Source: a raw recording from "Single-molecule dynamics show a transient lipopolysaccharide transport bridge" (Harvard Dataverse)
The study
The authors label one subunit at a time (LptA, B, C, D or E) of the machinery that carries LPS from the inner to the outer membrane, and film single molecules by TIRF in bacteria, inferred to be live Escherichia coli.

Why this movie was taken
It is one of many recordings made to compare LptB with and without arabinose induction of an LptC-LptA fusion protein; this one is induced, by its file name (dose unknown). Yellow to white: labelled LptB, the cytoplasmic ATPase of the inner-membrane complex (inferred from strain numbers; tag and dye unknown). Blue: cell bodies from one inverted phase-contrast still taken about 20 s earlier and repeated in every frame, so it cannot show change and may be offset. Single panel, 150 frames at 0.10 s, 0 to 15.2 s, the start of a 41 s recording; no stimulus during it. Spot-rich 30.7 µm crop, 0.080 µm per pixel, smoothed, static background subtracted, fixed contrast with the brightest objects saturated, no bleach or drift correction. Only the coverslip side of cells is lit; spots may vanish by bleaching, blinking or leaving the lit zone, and some may be dye on the glass. Brightness and spot counts are not comparable between movies.

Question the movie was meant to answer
How do labelled LptB spots behave, in position and over time, in cells induced to make the LptC-LptA fusion, for comparison with uninduced cells?

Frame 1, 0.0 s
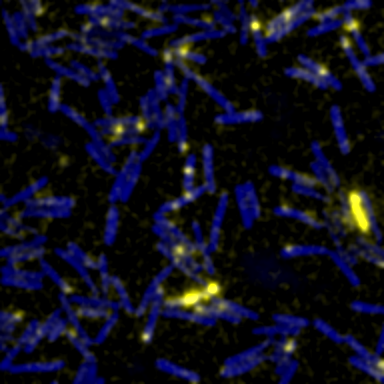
These rod-shaped bacteria, presumably E. coli, build an outer membrane whose outer surface depends on LPS made at the inner membrane. In work on E. coli, two LptB ATPases sit on the cytoplasmic face of LptF and LptG. Their ATP cycles extract LPS and push it through LptC, along a periplasmic bridge of LptA, to LptD-LptE in the outer membrane. LptB never enters the periplasm, but its motion can report what its complex is attached to. A free inner-membrane complex should diffuse, whereas one bridged to the slow-moving outer-membrane translocon should be held nearly still. Induced LptC-LptA fusion could change how often, or how long, complexes are held.

At the start, labelled LptB is sparse and uneven: many cells show only faint haze, while others carry one or a few discrete spots along the body or near a pole. The spots could be confined complexes, and the haze could be LptB moving too fast to resolve, out-of-focus label or autofluorescence. One rod is saturated along its length, perhaps an overlabelled or damaged cell, so it cannot be read as single molecules. A faint spot away from any cell may be dye on glass. Mobility cannot be judged from one frame.

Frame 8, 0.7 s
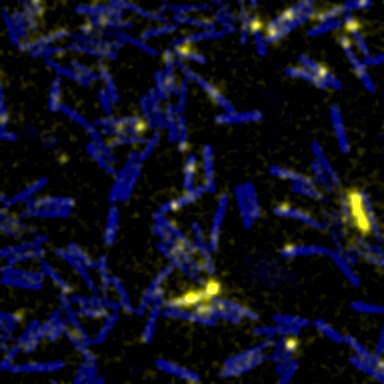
Some LptB is held nearly still in the membrane of these cells. Several spots along cell bodies and near poles stay within roughly 0.2 µm for 0.7 s, including those near the ends of the two curved rods, which waver in brightness without travelling along the cell. A freely diffusing inner-membrane complex of typical mobility (about 0.1 µm²/s in other work) would probably wander about half a micrometre in this time. Attachment through an LptA bridge to the outer-membrane translocon would explain this, but so could crowding or confinement at a pole. The faint spot away from any cell also stays put, so stillness alone does not prove bridging.

Other signals are shorter-lived. A spot at one cell pole fades by about 0.4 s without a visible path away, while another appears in the clustered rods and persists. Bleaching or blinking, or a switch between held and fast-moving LptB, could explain these changes; this interval cannot separate them.

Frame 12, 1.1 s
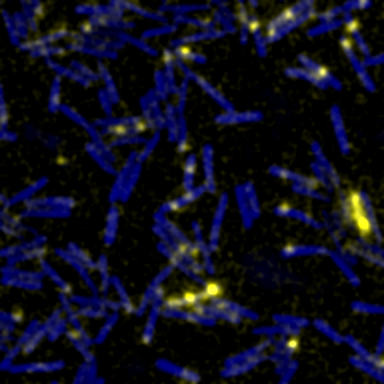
Much of the LptB that was held at 0.7 s is still held 0.4 s later. The spots near the ends of both curved rods stay put through every frame, as do several on other rods, so these molecules have now been confined for about 1.1 s. Free diffusion at the rate assumed earlier would probably have carried them well over half a micrometre, so confinement becomes more likely, although a bridge to the outer membrane is still only one possible cause. A bright spot lower in the field ends about 0.25 µm from where it began, whereas the off-cell spot has shifted only about 0.05 µm. Localisation error alone is therefore unlikely; that LptB may be moving within a small area, or a second molecule may lie beside it.

Other LptB signals switch quickly. A mid-body signal on one long rod is lost within about 0.1 s, while the pole spot that had faded by 0.4 s is lit again from about 0.9 s, within 0.3 µm of its old place. Neither leaves a resolved path, which fits blinking or bleaching, or molecules switching between held and fast states.

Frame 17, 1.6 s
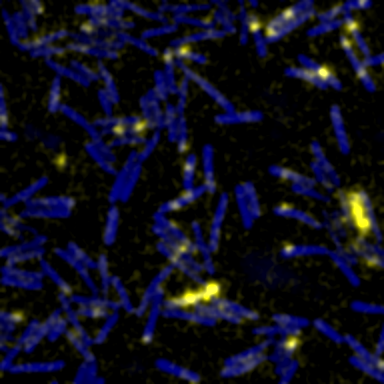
Held and mobile LptB appear to coexist in these cells. The pole-proximal spots on both curved rods remain in place, so those molecules have now been confined for about 1.6 s, and two foci about 1.8 µm apart in a group of rods left of centre also keep their positions. Because both sit away from the curved rods' poles, trapping at a pole becomes a less general explanation. A bridge to the outer membrane, or a slow cluster, remains possible. The off-cell spot is just as persistent, though.

Between the two brightest foci in the clustered rods, signal changes from frame to frame and fills the gap by 1.6 s. LptB probably moves along the membrane between the more stable sites there, but near-saturated signal from several molecules prevents following one. A spot on a crossed pair of rods stays lit in the same place throughout. Its lower brightness at 1.3 s is within its ordinary frame-to-frame fluctuation, so such dimming should not be counted as complex dissociation.

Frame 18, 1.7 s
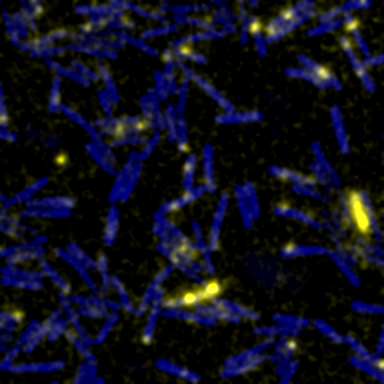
The held LptB population has not visibly changed over this single 0.1 s step. The molecules near the poles of both curved rods remain, now confined for about 1.7 s, but this step adds little, since a free complex would probably move only about 0.2 µm in that time.

Signal is reshaped where label is dense. In the clustered rods, the bridge between the two bright foci thins while both foci stay, which fits mobile LptB passing between more stable sites, although blinking would look similar. The saturated rod changes from an uneven to a smoother streak, so its label may be mobile, but clipping hides the details.

Elsewhere, the spots on the crossed rods and on a rod lower in the field dim almost in place, while the off-cell spot brightens. Because probable dye on glass fluctuates too, these changes do not indicate that LptB complexes assembled or dissociated.

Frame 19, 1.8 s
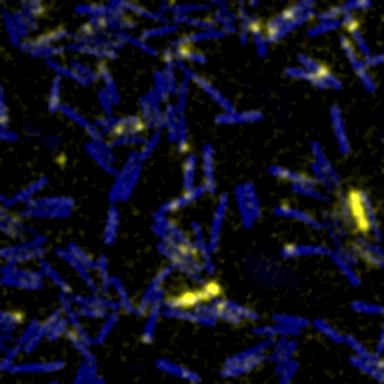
One LptB signal is lost and another appears within 0.1 s, while most held molecules stay put. The spot on a rod low in the field, which had been dimming in place, is now gone with no new spot beside it. A membrane-bound complex released from a bridge would probably move only about 0.2 µm in this time and still be visible nearby, so bleaching or blinking is the simpler reading. LptB falling off LptF-LptG into the cytoplasm could also blur away this fast.

Among the rods below the two brightest foci, diffuse label now contains a compact spot. It lies about 1.5 µm from the nearer bright focus, too far for a membrane complex to travel in one frame, so it probably arose locally, by LptB slowing there, several molecules overlapping, or a dye turning on. One frame cannot show that it is held.

The pole-proximal LptB on both curved rods remains confined, now for about 1.8 s.

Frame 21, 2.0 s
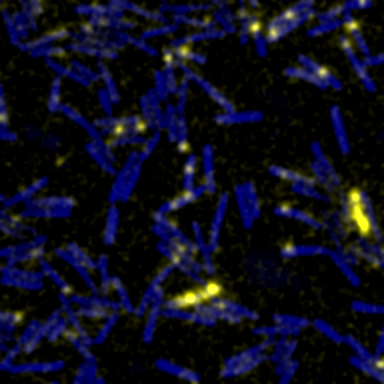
Confined LptB sits beside label that is moving or flickering. The molecules near the poles of both curved rods have now stayed put for about 2.0 s, and the paired foci left of centre also hold position as the haze between them thins. That fits mobile LptB passing stable sites, but blinking or bleaching would look similar.

In the saturated rod, a nearly continuous streak separates into a focus near one end and a longer patch toward the other. Dense label is probably redistributing along the cell, though clipping prevents reading this as assembly of Lpt complexes.

The compact spot that appeared below the brightest foci blurs at 1.9 s and is only faint at the same site by 2.0 s, so it is not clearly a newly held molecule. At the pole of a rod low in the field, the spot that faded before 0.4 s and relit by 0.9 s goes dark again at 1.9 s without a visible path. That on-off history favours blinking over repeated release. The off-cell spot also drops to about a quarter of its peak, then partly recovers, so such losses cannot be counted as LptB release.

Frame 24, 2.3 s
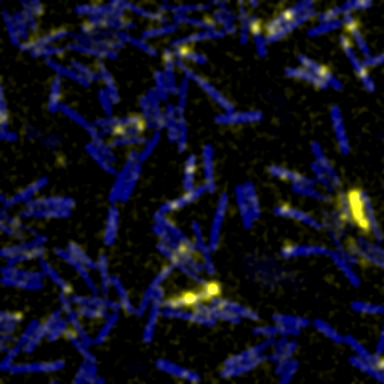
The LptB molecules near the poles of both curved rods remain confined, now for about 2.3 s, while other LptB signals turn over within a frame or two. A spot at the pole of a rod near the field's centre stays put through 2.2 s and is gone at 2.3 s with no new spot nearby. On a rod toward the upper right, a spot comes up at 2.1 s and holds its place to 2.3 s. The same site was lit at the start and again at 1.5 to 1.7 s, so this is a return, and a dye switching on and off at one held LptB is the simplest reading. The rod's other spot, about 2.5 µm away, stays lit throughout.

The spot below the brightest foci, which I had doubted, is visible again at 2.1 and 2.2 s at the same site, so confinement with blinking is now more plausible there.

In the saturated rod, the gap between focus and longer patch shifts by more than 1 µm, from near one end of the cell to near the other, in 0.1 s. That is too fast for typical membrane complexes, so it may be free cytoplasmic LptB or small fluctuations exaggerated by clipping.

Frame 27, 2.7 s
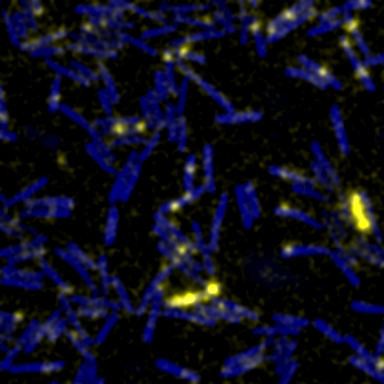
LptB near the poles of both curved rods is still confined after about 2.7 s, and the paired foci left of centre hold position as the signal between them clears. The upper-right spot that relit at 2.1 s has now lasted about 0.6 s in place, so it behaves like held LptB rather than a molecule passing through. A bridge to the outer membrane remains one explanation among several. On an oblique rod above the clustered rods, a spot flashes at 2.4 s and fades within a frame or two, too briefly to call held.

In the clustered rods, one bright focus stays compact while signal beside the other strengthens away from it, forming a patch about 2.5 µm long by 2.7 s. Mobile LptB probably spreads along that cell while some stays held, but dyes turning on along a dim tail already present at 2.3 s would look the same.

The saturated rod pinches into two parts at 2.4 s and rejoins by 2.6 s. This reversal weakens my earlier reading of a redistribution there; small fluctuations around clipping are enough.

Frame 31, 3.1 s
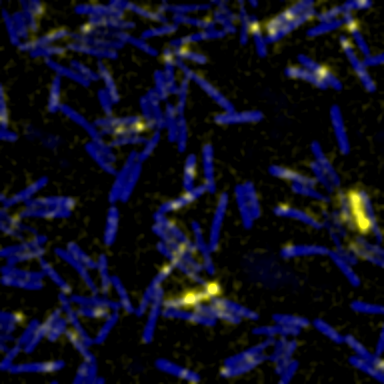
Held LptB outlasts the transient signal beside it in the clustered rods. The 2.5 µm patch fades along its outer tail, mostly by 2.9 s, leaving a compact focus in its old position. Mobile LptB may have spread away or been captured at the focus, but clipping hides any gain there, and bleaching or blinking of the tail's dyes would look similar.

On an oblique rod nearby, a spot comes up at 3.0 s and keeps its place at 3.1 s. It lies at the site that flashed at 2.4 s, so a held LptB whose dye had briefly been dark is at least as likely as a new arrival.

The upper-right spot that relit at 2.1 s is gone by 3.0 s. Because this site has already switched on and off, blinking is the likelier reading than release. The off-cell spot also vanishes by 2.8 s, showing that loss need not mean release. LptB near both curved rods' poles remains confined for about 3.1 s, but the lower rod's spot drops at about 3.0 s to roughly half its brightness in place. One of two labels there going dark, as could happen in a complex with two LptB subunits, would do this; so would a dimmer position in the lit zone.

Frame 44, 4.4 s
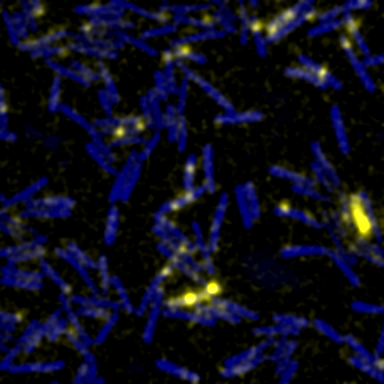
Some LptB confinement now spans several seconds. At the pole of the upper curved rod, LptB is still in place after about 4.4 s, when free diffusion at the rate assumed earlier would probably have carried it about a micrometre. The lower curved rod's spot recovers briefly at 3.8 s and then dims to under half its first brightness, but it stays above background and does not move along the cell. Dimming in place fits a dye change or loss of one label better than release from an LptA bridge.

The oblique-rod spot that arose at 3.0 s is still there at 4.4 s, so it behaves like held LptB. The upper-right site that went dark before 3.0 s relights at 3.3 to 3.5 s and again at 3.9 to 4.1 s, which favours a blinking dye on LptB that never left. A spot on a rod low in the field that came up at 2.8 s disappears by 3.5 s. On an upper-right rod, another focus loses about a third of its brightness near 4.1 s while its centre shifts by about 0.15 µm. Two LptB molecules too far apart to share one complex probably overlapped there, and one went dark. The paired foci left of centre swap relative brightness but not position.

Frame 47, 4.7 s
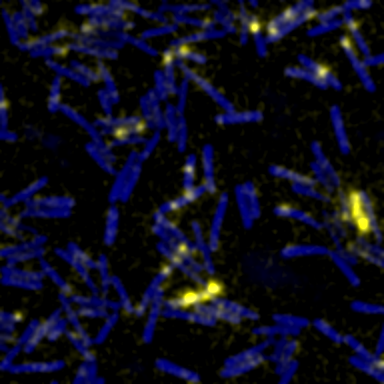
LptB still exchanges around stable sites while the held molecules keep their places. In the clustered rods, signal on the outer side of one bright focus weakens as the gap between the two foci fills, most strongly at 4.6 s, then partly thins by 4.7 s. Both foci stay put. This repeats the pattern seen near 1.6 s and fits mobile LptB passing between sites, although overlapping blinks near saturation could produce it too.

On the upper curved rod, the pole-proximal LptB dims at 4.5 s and looks broader by 4.7 s without moving along the cell. Its confinement now reaches about 4.7 s, and the dimming is not evidence of release. The lower curved rod's pole still carries its dimmer spot in the same place, so LptB has been held there since the start as well.

The spot that arose on the oblique rod at 3.0 s remains in place after about 1.7 s, strengthening the case for confinement, though not for an LptA bridge specifically.

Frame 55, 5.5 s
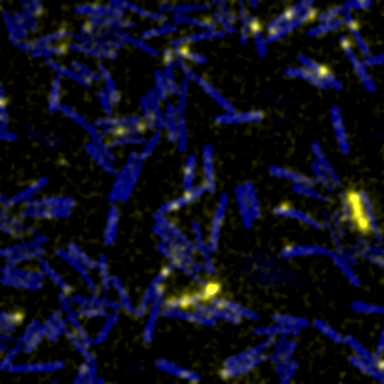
Not every site I called stable holds its LptB. In the clustered rods, one bright focus collapses within 0.1 s, at 4.8 s, into a streak along the cell. The streak thickens into a patch by 5.1 to 5.2 s, and its brightest part now lies about 0.5 µm farther from the other focus, which stays put. LptB leaving the site and spreading along the membrane would do this, but so would one dye switching off to expose weaker label beside it. The sudden drop, and the streak already present there beforehand, favour the latter for at least part of the signal.

LptB at the upper curved rod's pole is compact and bright again at the same place after about 5.5 s, confirming that its dimming was not release. The lower curved rod's spot also brightens somewhat in place without regaining its first level. The oblique-rod spot has lasted about 2.5 s, while a focus in the crossed rods above the cluster, lit since the start, is lost in place near 5.0 s. The off-cell site lights again at 5.3 s where it was lit before, as a blinking dye on the glass would.

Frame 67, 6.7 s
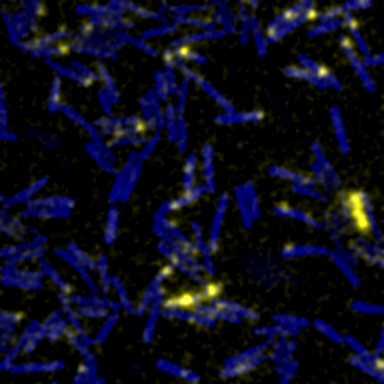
LptB in the clustered rods regains a compact focus: the loose patch left by the 4.8 s collapse stays mostly diffuse until about 6.5 s, then at 6.7 s concentrates into a bright spot about 2.2 µm from the other focus, which dims in place. Mobile LptB may have been captured there, or a dye may have turned on. Nothing resolved crosses between them, so the brightness swap need not be transfer.

The LptB near the upper curved rod's pole has now stayed put for about 6.7 s. The lower curved rod's spot dips around 6.3 s, then recovers at the same site, which favours fluctuating dye on held LptB, although recapture at one site is possible.

One of the paired foci left of centre largely fades between 6.5 and 6.7 s while its partner stays. On an upper rod, a spot lit since the start falls to about half by 5.7 s as its centre shifts by about 0.2 µm, and the remainder is gone by 6.4 s. Two neighbouring LptB molecules losing their dyes one after the other explains this better than a complex leaving its bridge. The oblique-rod spot persists after about 3.7 s.

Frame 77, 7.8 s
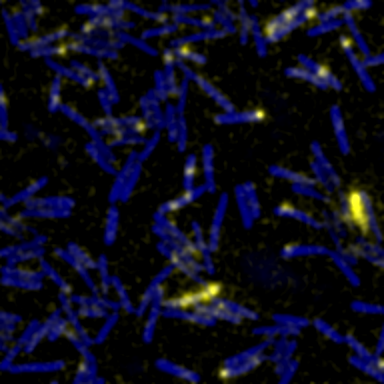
Poles of these rods gain LptB signal abruptly while long-held molecules elsewhere stay put or drop out. On a horizontal rod above the field's centre, a pole site that flashed for one frame at 6.7 s lights brightly at 7.8 s. The pole of a rod near the bottom, lit at 5.1 to 5.9 s, lights again from 7.5 s. Blinking of LptB held there, or capture of mobile LptB, could explain both, and neither has yet been followed long enough to call it held.

The oblique-rod spot is bright through 7.2 s and gone one frame later, giving a minimum dwell of about 4.2 s. A spot on an upper-right rod, present since the start, is lost as suddenly at 6.9 s. Neither leaves a displaced spot, so bleaching is the likelier cause. In the saturated rod, a focus that had kept to one end since the start disappears at about 7.1 s and exposes changing, diffuse label, so that cell contained held as well as mobile LptB.

In the clustered rods, the focus I thought might mark capture at 6.7 s loosens by 7.0 s, so lasting capture looks unlikely. LptB at the upper curved rod's pole remains confined after 7.8 s, and the lower rod's dimmer spot persists in place.

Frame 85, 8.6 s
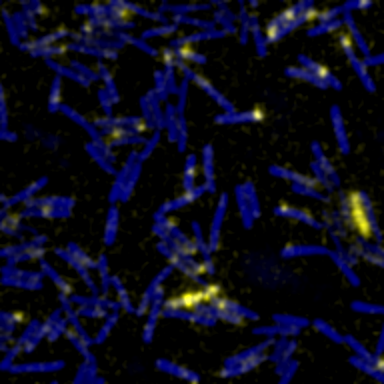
LptB sites keep regaining signal in the same places, which fits long-lived confinement seen through dyes that switch on and off. The paired focus left of centre that faded before 6.7 s partly returns at 8.3 s at its old position beside its partner and persists to 8.6 s. The same molecule blinking back on is the simplest reading, though capture of another LptB at a preferred site is possible. Toward the lower left, a spot lit since the start goes dark at 7.7 s and is back at full brightness in the same place by 8.1 s.

The pole spot on the horizontal rod stays put from 7.8 to 8.6 s, so that LptB now behaves as held. By contrast, the one at the pole near the bottom fades in place by about 8.3 s. Near the centre, a focus that had held its place for 8.0 s drops to background within two frames. Neither loss leaves a displaced spot to suggest a released complex.

A new spot comes up above the clustered rods at 8.3 s and lasts to 8.6 s without a visible approach. LptB at the upper curved rod's pole remains confined after about 8.6 s, and the lower rod's stays weak in place.

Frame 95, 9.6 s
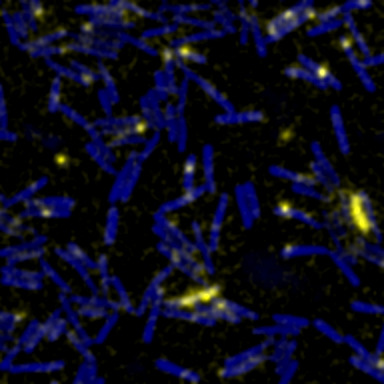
Held LptB keeps its place while several recently regained signals drop out, so recovery at a site does not guarantee long residence. The pole spot on the horizontal rod steps down by about a quarter to a third at 8.9 s and is gone by 9.5 s, after a minimum dwell of about 1.6 s with no displaced spot; two labels going dark in turn would give such steps. The left-of-centre focus that partly returned at 8.3 s also fades in place, while its partner remains. Blinking or bleaching explains both at least as well as release from an LptA bridge.

In the clustered rods, the second of the two original bright foci loses about half its signal between two frames at 8.9 s and leaves mainly the streak. Label that stayed put has gone dark there, exposing LptB spread along the cell. The spot above this cluster is lost by 8.8 s, so it was brief, whereas the lower-left one stays lit. LptB at the upper curved rod's pole stays confined after about 9.6 s, with the lower rod's still weak.

Two compact spots appear away from any visible cell at 9.6 s, one of them exactly where the off-cell spot was first seen. They are probably dye on or near the glass, showing that sudden appearance alone does not mean LptB capture.

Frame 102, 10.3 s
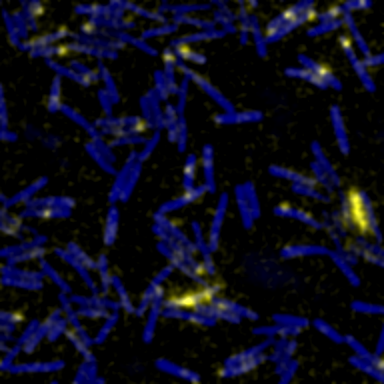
Long-held LptB stays put as signal shifts between sites in the clustered rods. There, the part of the streak farther along the cell fades from about 10.0 s, and by 10.2 s the brightest focus lies about 1.4 µm away, at the other site. Mobile LptB could have been captured there, but both sites already carried label and no spot crosses between them, so unequal blinking or bleaching is at least as likely.

LptB at the upper curved rod's pole remains confined after about 10.3 s, though it dims at 9.7 s, recovers, and is weaker again at the end. The lower rod's spot weakens but stays above background. The spot near the lower left brightens at 10.0 s in the place it has occupied since the start. The site just above the clustered rods that was lit at 8.3 to 8.6 s lights again by 10.2 s, and a spot on an upper-left rod, visible since about 4.5 s, sharpens. These are returns at used sites, so blinking of held LptB is a simpler reading than new captures.

Both off-cell spots are gone by 9.8 s, consistent with dye blinking on, or briefly touching, the glass.

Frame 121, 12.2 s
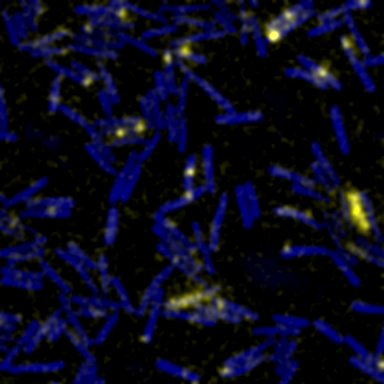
One long-held LptB signal is lost while many others persist. The spot near the upper curved rod's pole is still bright at 10.5 s and gone one frame later, giving a minimum dwell of about 10.5 s. No displaced spot follows, and only haze spreads along that rod by 12.2 s, so bleaching or blinking is at least as likely as release from an LptA bridge. Toward the lower left, another spot lit from the start, apart from one brief gap, fades to near background at 10.7 to 10.8 s. By contrast, foci on the crossed rods, near the upper centre and near the field's centre have stayed in place for the full 12.2 s.

Other sites regain signal where they had lost it. The paired focus left of centre is clear again from about 11.7 s beside its partner, which favours blinking of held LptB, though recapture at a preferred site is possible. The lower curved rod's weak pole spot persists throughout.

In the clustered rods, the bright focus loosens by 10.9 s, signal regroups at 11.2 s, then the streak dims; mobile LptB, blinking and bleaching may all contribute. The spot above this cluster is lost again by 10.7 s, and the upper-left one weakens. At an upper-right pole lit since about 0.3 s, LptB signal rises by about half at 10.6 s and saturates by 12.2 s, perhaps because another molecule there lit up or joined it.

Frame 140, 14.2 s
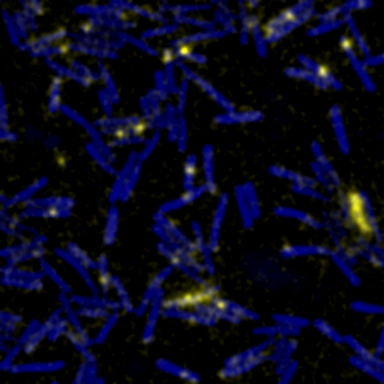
Some LptB stays held while other sites lose their signal, again without visible escape. The upper curved rod, which lost its spot by 10.6 s, has only changing haze and no lasting pole focus through 14.2 s. Bleaching or departure is therefore likelier there than a brief blink. The lower rod's pole signal persists weakly in place.

At the upper-right pole, the signal that brightened at 10.6 s stays high until 13.9 s, then falls by about half by 14.2 s. The change undoes the earlier gain at a site occupied since the first second, so loss of the added label is more likely than departure of all the LptB. Near the lower-right edge, a spot held since the start is lost within two frames at about 13.4 s. Left of centre, one paired focus weakens at 12.5 s and is back in place by 12.9 s, fitting blinking of held LptB.

In the clustered rods, the streak regroups into foci at 12.9 s and spreads again by 13.3 s, whereas a neighbouring focus fluctuates but keeps its site for about 2 s. Mobile and confined LptB probably coexist there, although overlapping blinks could reshape the streak. The off-cell spot relights at 14.0 s in its original place, as a blinking dye on the glass would.

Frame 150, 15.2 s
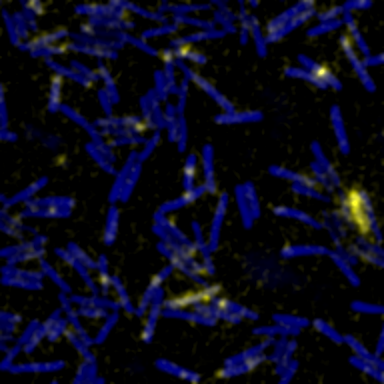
LptB remains held at several sites to the end of this segment, while other sites lose signal or blink. Two foci on neighbouring rods near the centre are still lit where they were at the start. One is as steady as the best-held spots, while the other wanders slowly within about 0.2 µm of its mean position, as loosely confined LptB or two close molecules blinking in turn would. The focus beside the streak in the clustered rods has now held its site for about 3 s, although it dims at 15.2 s. Left of centre, one paired focus drops out by 14.4 s and stays dark, while its partner flickers in place.

On one upper-right rod, a mid-body focus held since the start is lost at about 14.3 s, and the pole focus brightens once more before fading by 15.1 s. On another rod nearby, a pole focus present through 15.0 s gives way by 15.2 s to a weak streak about 2 µm along the cell. This resembles release, but a membrane complex would probably move only a few tenths of a micrometre in that time. Dye loss exposing other mobile label is likelier, although LptB escaping into the cytoplasm could spread that fast.

The off-cell spot vanishes by 14.4 s and returns at the same site at 15.2 s. If it is dye on glass, it can blink without any Lpt complex, so dark gaps cannot time bridge dissociation.

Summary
In E. coli, LptB powers LPS extraction by LptF-LptG. The LPS then passes through LptC and an LptA bridge to LptD-LptE. LptB stays on the cytoplasmic side, so its stillness can only hint that its complex is bridged.

Over 15.2 s, much of the punctate LptB stayed confined while other label was diffuse, probably mobile. Of 52 spots counted in the first second, 22 never went dark at their site, and the typical held spot scattered by only about 0.04 µm. At the upper curved rod's pole, signal kept its place until 10.5 s, was lost by 10.6 s, and left only weak haze. The lower rod's pole signal fell to about half near 3.0 s and then stayed weakly in place to the end. One of the paired foci left of centre faded and returned until it went dark by 14.4 s. An oblique-rod spot lasted from 3.0 s to at least 7.2 s.

In the clustered rods, two bright foci lay on a streak along the cell. One was lost abruptly at 4.8 s and the other in steps by about 9 s, leaving the dimming streak. Bleaching of held label over mobile LptB is the simplest reading. No resolved molecule was followed moving away from a site, so no release from a bridge was demonstrated.

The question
The movie answers this partly. In these induced cells, many LptB spots stay within about 0.1 µm for seconds, beside haze and changing streaks that suggest a faster population. Sites on the crossed rods at upper right and near the upper centre carry signal continuously from 0 to 15.2 s. The frames from 4.4 to 10.3 s show long confinement best. Those at 1.8, 2.3, 7.3 and 10.6 s show spots lost within a frame or so with nothing displaced beside them, as bleaching would look. Dwell times are only minima, because dyes bleach and blink. Two uninduced recordings from the same dataset also contain LptB spots that hold position as tightly and stay lit for all 15 s, so such holding does not require induction. Whether induction changes how often or how long it happens needs measured tracks corrected for bleaching.

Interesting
Signal returns to the same sites, as left of centre (8.3 and 11.7 s) and at the lower left (8.1 s). This could be one held molecule blinking, or a preferred site capturing new LptB. I am confident of the returns but not the cause; an off-cell spot also returns in place several times. Varying laser power and using fixed cells would measure blinking, and two-colour LptB would test replacement.

Some sites lost signal in steps. On two upper-right rods the centre moved by about 0.15 to 0.2 µm at the step, too far for two LptB in one complex, so neighbouring complexes probably lay close together. At the lower curved rod's pole there was no clear shift, which would allow two labels in one LptB pair. Counting steps at known labelling efficiency would test this.

Several persistent signals lie near poles. LptB might be trapped there, or translocons might be retained in slow-turnover polar outer membrane. There is a precedent in E. coli: when a colicin links the inner-membrane protein TolA to outer-membrane proteins, TolA slows to outer-membrane mobility and shifts toward the poles [PMC5852019]. This is uncertain here because positions were not normalised and the cell outlines may be offset. Mapping LptB alongside labelled LptD would test it.

